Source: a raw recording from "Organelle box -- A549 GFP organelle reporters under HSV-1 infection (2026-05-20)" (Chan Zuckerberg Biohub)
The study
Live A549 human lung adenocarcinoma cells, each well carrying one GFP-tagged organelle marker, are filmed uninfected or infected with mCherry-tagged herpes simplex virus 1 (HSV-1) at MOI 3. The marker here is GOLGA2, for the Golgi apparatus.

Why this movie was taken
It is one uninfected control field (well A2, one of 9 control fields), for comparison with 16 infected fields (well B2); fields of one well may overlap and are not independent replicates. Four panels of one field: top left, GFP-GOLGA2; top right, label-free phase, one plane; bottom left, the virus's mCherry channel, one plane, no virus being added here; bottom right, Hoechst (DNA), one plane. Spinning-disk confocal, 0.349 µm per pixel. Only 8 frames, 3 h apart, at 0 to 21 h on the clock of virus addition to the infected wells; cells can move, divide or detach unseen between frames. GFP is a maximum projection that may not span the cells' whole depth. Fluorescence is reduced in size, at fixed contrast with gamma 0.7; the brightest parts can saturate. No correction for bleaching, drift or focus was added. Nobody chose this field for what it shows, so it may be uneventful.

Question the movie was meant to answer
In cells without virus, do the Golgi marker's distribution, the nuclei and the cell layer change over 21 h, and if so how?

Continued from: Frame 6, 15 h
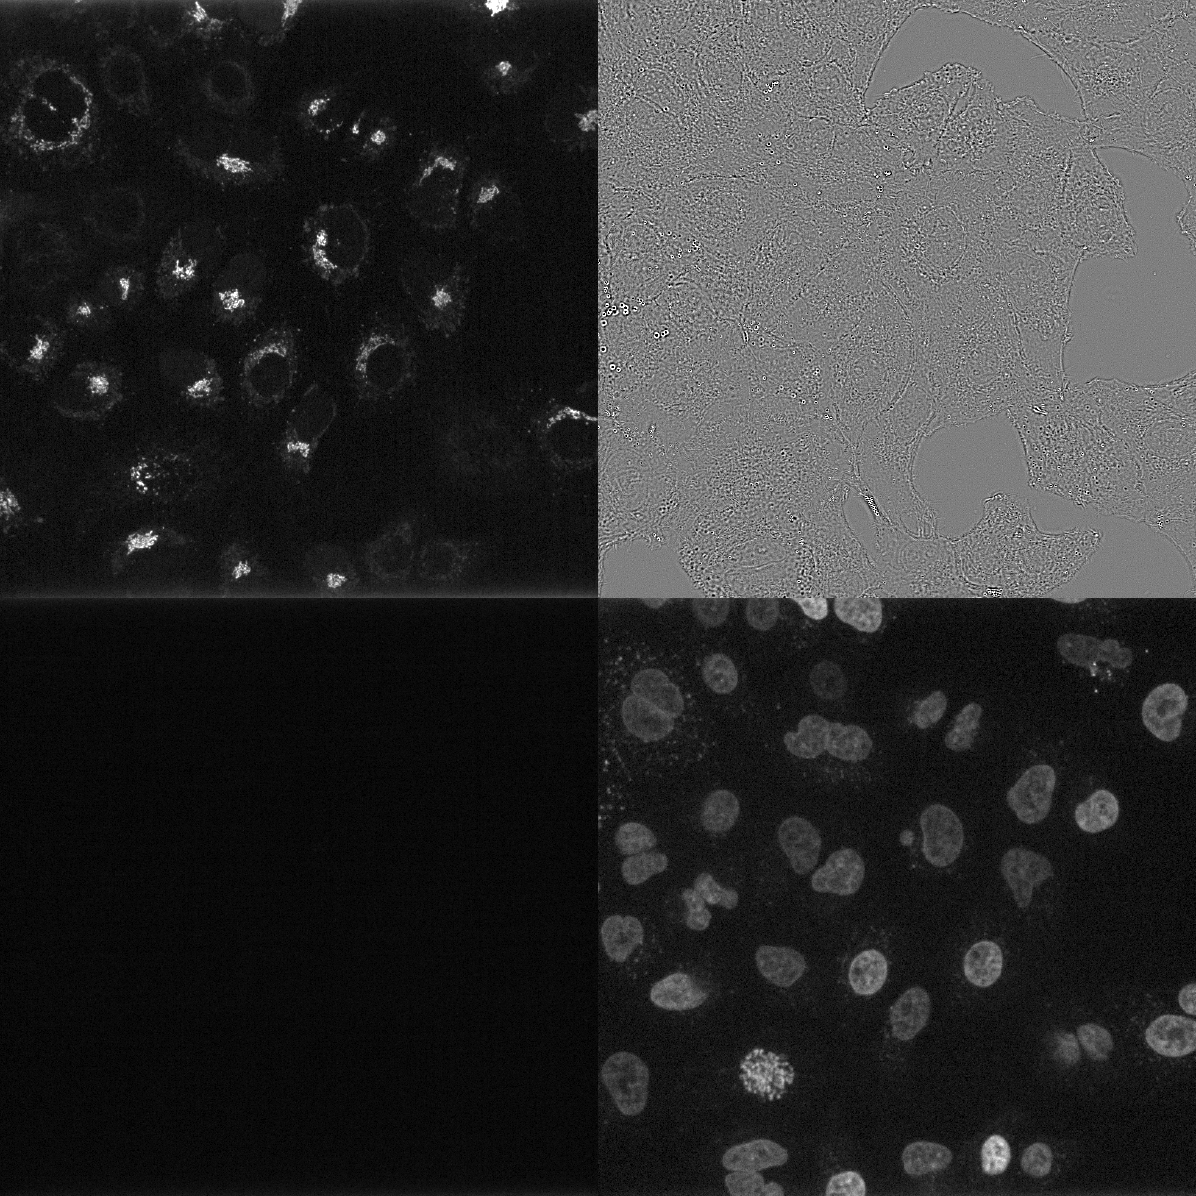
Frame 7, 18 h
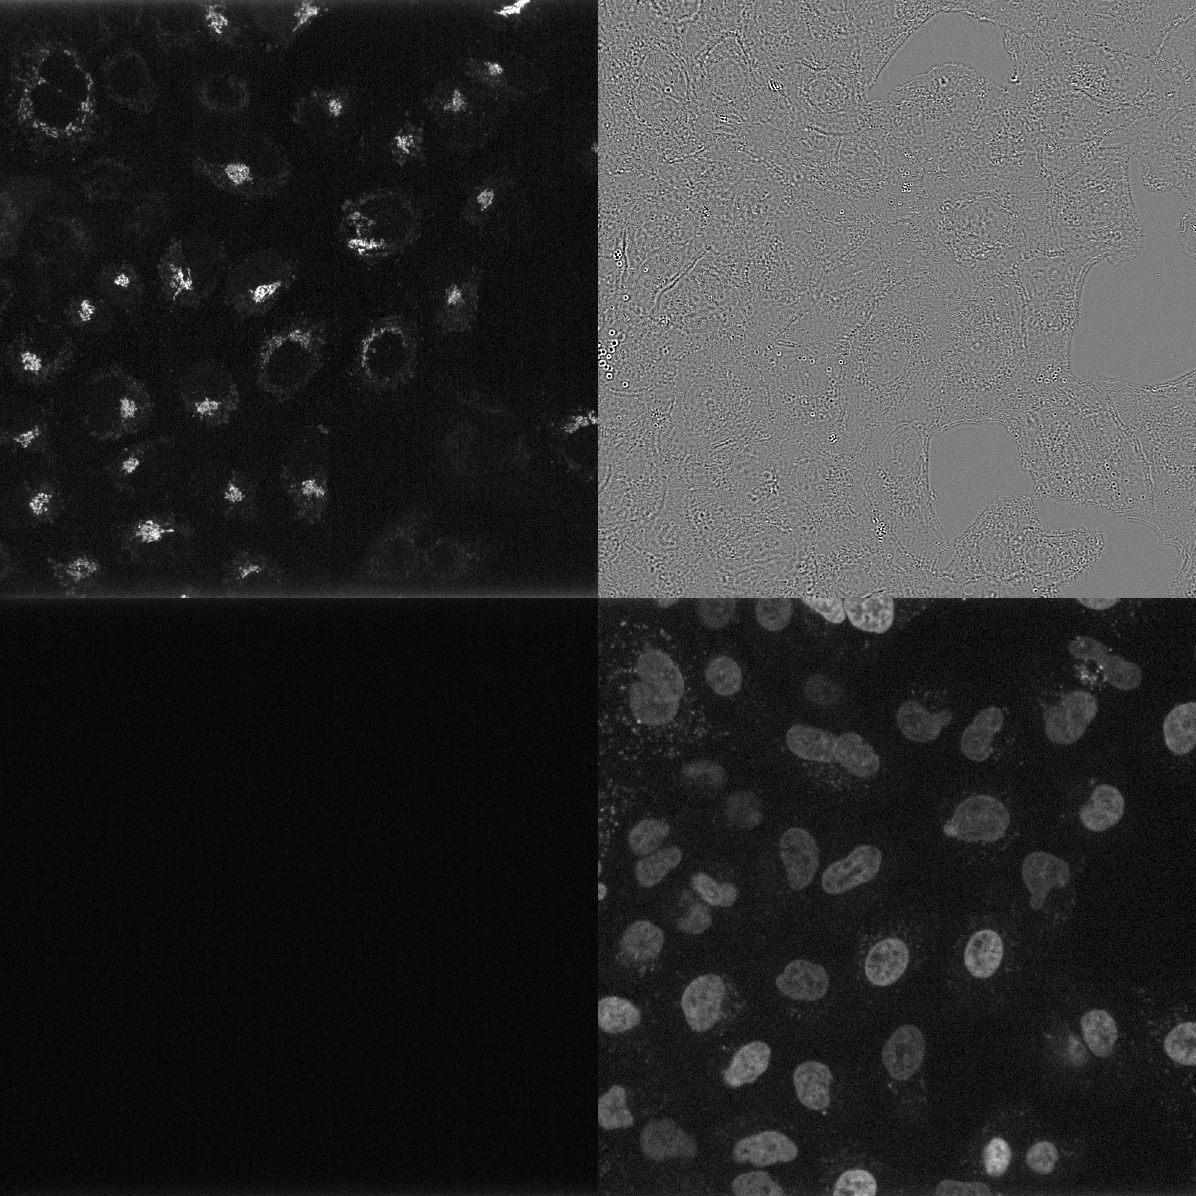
The cell caught entering mitosis has completed chromosome segregation and rebuilt its Golgi. Two smooth nuclei now occupy the place of the condensed chromatin, and the scattered GFP-GOLGA2 puncta have become two compact clusters, one on the outer side of each nucleus. This directly links dispersal to recovery within 3 h. In other cells, loss of CDK1 activity lets GM130 tether vesicles again and dynein regather membranes.

The upper central daughters' nuclei have enlarged, and the Golgi fragment between them is gone, probably absorbed. A left-hand cell with weak GOLGA2 appears to have divided unseen, as two dim nuclei replace one. The abutting paired nuclei still share one tighter Golgi, strengthening binucleation.

One upper-right cell has apparently crawled toward the upper gap with its Golgi leading. The daughter that had been migrating has mostly crossed the lower edge, so its Golgi can no longer be scored; a daughter of the earlier central pair is now crawling in the same direction beside the remaining gap, its Golgi on the leading side. Spreading cells close nearby gaps and narrow others. mCherry stays at background.

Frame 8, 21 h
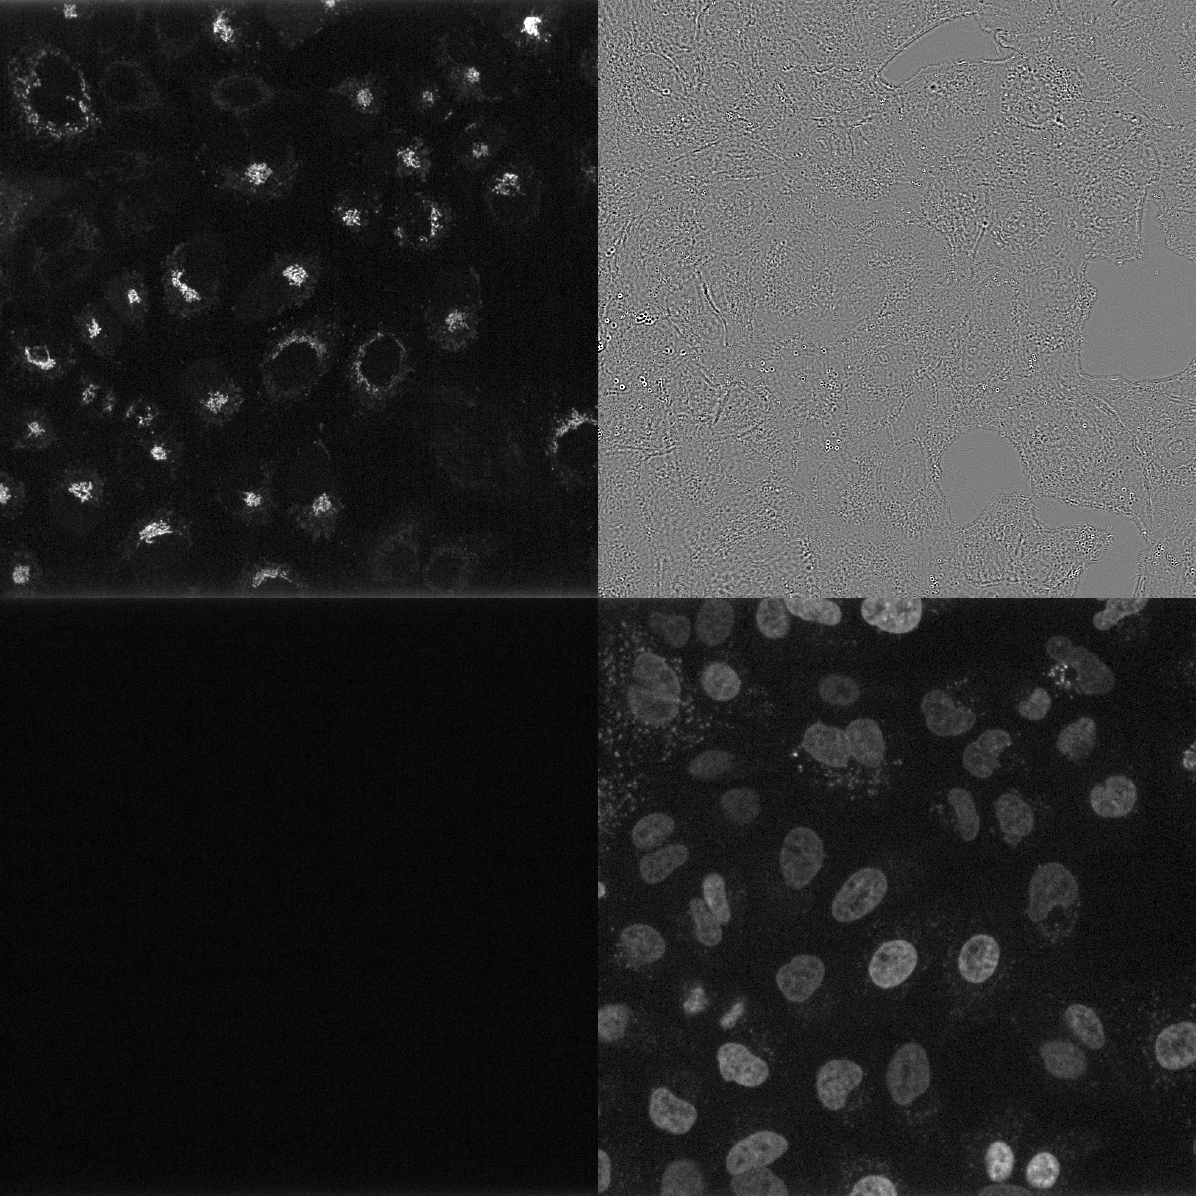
Division has now been caught at the stage the earlier intervals skipped: Golgi being shared out as chromosomes finish separating. In the lower left, one large nucleus has become two condensed, bar-like chromatin masses, typical of late anaphase or telophase. Its single ribbon is now several small GFP-GOLGA2 clumps, on the outer side of each mass and some between them. Regathering apparently begins before the nuclei fully re-form, probably as CDK1 activity falls.

Two more cells, one upper central and one upper right, have divided unseen. Each has two smaller nuclei with their own GOLGA2 clusters, though one upper central daughter's remains in loose pieces, perhaps still relinking.

The abutting nuclei still share one compact Golgi. Cells have spread further, narrowing the remaining gaps, and mCherry stays at background. Over 21 h, uninfected cells thus divide, migrate and remodel their ribbons; the clear dispersal seen at mitosis was transient, while some interphase cells keep looser perinuclear networks.

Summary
These A549 cells hold the Golgi as a ribbon beside the nucleus, take it apart to divide, then rebuild it in each daughter while the sheet spreads. From other work, dynein and centrosome-anchored microtubules gather the ribbon, and mitotic kinases acting partly on GOLGA2 disperse it. At 0 h most clearly labelled cells had one compact juxtanuclear cluster. Newly divided pairs appeared in every interval except 9 to 12 h, most often at 9 h (three, plus one probable at the edge) and 15 h (four). New daughters had small, often lobed nuclei and, where labelling was clear, their own Golgi clusters; by 12 h the 9 h daughters' nuclei had enlarged by about 40% and smoothed. At 15 h a cell with condensed chromosomes showed its ribbon broken into puncta; by 18 h its place held two nuclei with compact clusters. At 21 h another cell held small Golgi clumps around two separating chromatin masses. Interphase ribbons also loosened and tightened. Nuclei in view rose from roughly 30 to 50, and open substrate fell from about 30% to about 5% of the field.

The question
Yes, all three change without virus, but the Golgi's basic arrangement persists. Compact or arc-shaped perinuclear clusters dominate from 0 to 21 h. Clear dispersal accompanies mitosis and reverses within 3 h (15 and 18 h); loose networks and rings also occur in interphase. Nuclei divide, enlarge and change shape (6, 9, 12 and 15 h), and the sheet becomes nearly continuous (0 versus 21 h). Nuclear Hoechst signal falls by about half, and by about a third in two other fields of this well, so dimming here needs no virus; dye loss, dilution by division and focus could each contribute. The movie answers partly: the overall trend is clear, but 3 h sampling hides most mitoses, faintly labelled cells are hard to score, and this is one field. It cannot show what HSV-1 does; mCherry remained at background throughout.

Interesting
1. Two abutting sister nuclei had separate Golgi clusters at 12 h but shared one from 15 to 21 h. Cytokinesis may have failed, letting centrosomes and Golgi merge. Confidence is moderate because cells may overlap. Membrane and centrosome markers, filmed every few minutes, would test this.

2. The lower-right sister nuclei, formed by 3 h, had not grown by 21 h (about 150 µm² or less each), while other daughters' nuclei enlarged. Their Hoechst signal was not steady: one sister dimmed by 15 h and was bright again at 21 h, probably partly focus. Their apparently shared cell may be binucleate and arrested or stressed. The lack of growth is clear, the cause uncertain. A FUCCI cell-cycle reporter, p21 staining and a membrane marker would help.

3. Hoechst puncta outside the nuclei became conspicuous around some cells, notably the large multinucleate cell and the abutting pair (15 and 21 h). Bright puncta rose about fourfold in the field, faster than the nuclei, and also rose in two other uninfected fields of this well, which makes a focus accident here unlikely. They could be dye in lysosomes, cytoplasmic DNA or mycoplasma; the identity is unknown. LysoTracker, anti-DNA staining, mycoplasma PCR and dye-free controls would separate these.

